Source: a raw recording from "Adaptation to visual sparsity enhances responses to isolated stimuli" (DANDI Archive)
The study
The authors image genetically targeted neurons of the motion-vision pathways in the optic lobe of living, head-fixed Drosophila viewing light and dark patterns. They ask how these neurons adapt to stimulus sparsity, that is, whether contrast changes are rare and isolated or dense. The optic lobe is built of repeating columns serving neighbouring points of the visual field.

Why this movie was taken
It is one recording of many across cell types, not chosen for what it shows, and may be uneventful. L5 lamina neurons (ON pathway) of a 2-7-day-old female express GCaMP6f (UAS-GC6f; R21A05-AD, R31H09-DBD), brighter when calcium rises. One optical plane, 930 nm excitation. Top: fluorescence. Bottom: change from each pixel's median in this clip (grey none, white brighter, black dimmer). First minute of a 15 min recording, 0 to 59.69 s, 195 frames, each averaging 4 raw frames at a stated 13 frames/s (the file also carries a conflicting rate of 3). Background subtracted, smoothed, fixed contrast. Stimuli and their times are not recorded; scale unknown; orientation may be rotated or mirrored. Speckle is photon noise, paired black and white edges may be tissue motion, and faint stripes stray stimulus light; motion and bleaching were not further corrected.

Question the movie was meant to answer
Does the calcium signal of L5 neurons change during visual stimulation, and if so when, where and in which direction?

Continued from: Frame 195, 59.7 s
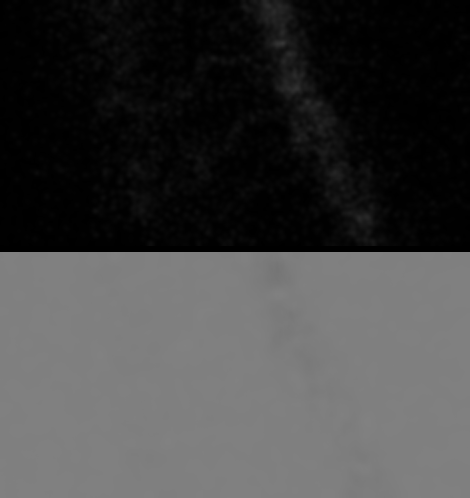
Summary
L5 cells, one per column, carry lamina signals into layered medulla arbors. They lack direct photoreceptor input [PMC5991427] and are reported to connect reciprocally with L1 in layers M1 and M5 [PMC7485980]. Light probably hyperpolarizes L1, cutting its inhibitory glutamate release and letting L5 calcium rise, although ON responses elsewhere in this pathway do not depend on that synapse alone [PMC6845231]. Here GCaMP6f marks a strong main layer and a weaker beaded one, probably two arbor layers of the same cells.

The terminals began at low calcium, with a brief local rise at one end at 0.3 to 0.6 s. They then rose together along the whole main layer seven times, about 2.0 s apart, peaking from 4.3 to 16.6 s. Each rose within about 0.3 to 0.6 s and largely cleared in about 1 s, without plateau or fading. No eighth event came, and they stayed quiet from about 18 to 25 s.

Later responses were sparser. Calcium crossed the sheet column after column in about 0.3 to 0.5 s near 27, 39, 47 and 56 s. The sweeps at 39 and 47 s ran opposite to those at 27 and 56 s. Weak rises at about 25, 38, 46 and 54 s preceded the sweeps, and a local response followed one at 40.9 s. The terminals ended at rest at 59.7 s.

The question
The movie answers this partly. L5 calcium clearly changes, and the clear responses are increases: compare the low state at 0.0 s with the whole main layer bright at 27.7 s, and the return to rest at 42.2 and 59.7 s. The partly raised layer at 9.2 s shows a transient clearing. Rises occur sheet-wide from 4.1 to about 17 s, then mainly as sweeps at 27, 39, 47 and 56 s, strongest in the main layer. Small dips below the median are not convincing decreases, because tissue shifts and the median itself could produce them. Without stimulus times, I cannot tie any rise to light or dark, or test adaptation to sparsity. The conflicting frame rate makes intervals provisional.

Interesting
1. The order of recruitment reverses along both layers: one direction near 27 and 56 s, the other near 39 and 47 s. The fainter layer leads in the first pair and trails in the second. Edges moving in opposite directions over columns cut at offset positions would explain both, and the fainter layer's beads at one end consistently rise with the middle of the main layer. I am confident of the order, moderately of the cause. Test it with logged edge directions and volumetric imaging that traces single columns.

2. The central cluster clears more slowly than its neighbours after most sheet-wide transients, even relative to its own peak, but not after the fifth and seventh or the 27 s sweep. At 5.5 and 40.9 s it and two matching beads of the fainter layer receive what looks like a second input. Variable local input therefore fits better than fixed slow clearance. Confidence is moderate. Test it with single-column recordings and a stimulus log, after motion correction with a calcium-insensitive co-label.

3. A weak, uneven rise precedes each of the four sweeps, by about half a second to 2.5 s. Before the 27 and 56 s sweeps it starts at the same end as the sweep. It could be a response to a weak leading edge or to a background change, which would let L5 report both. Sideways motion does not explain it, but changes of depth may contribute. Test it by aligning to the stimulus log over all 15 minutes and presenting each component alone.

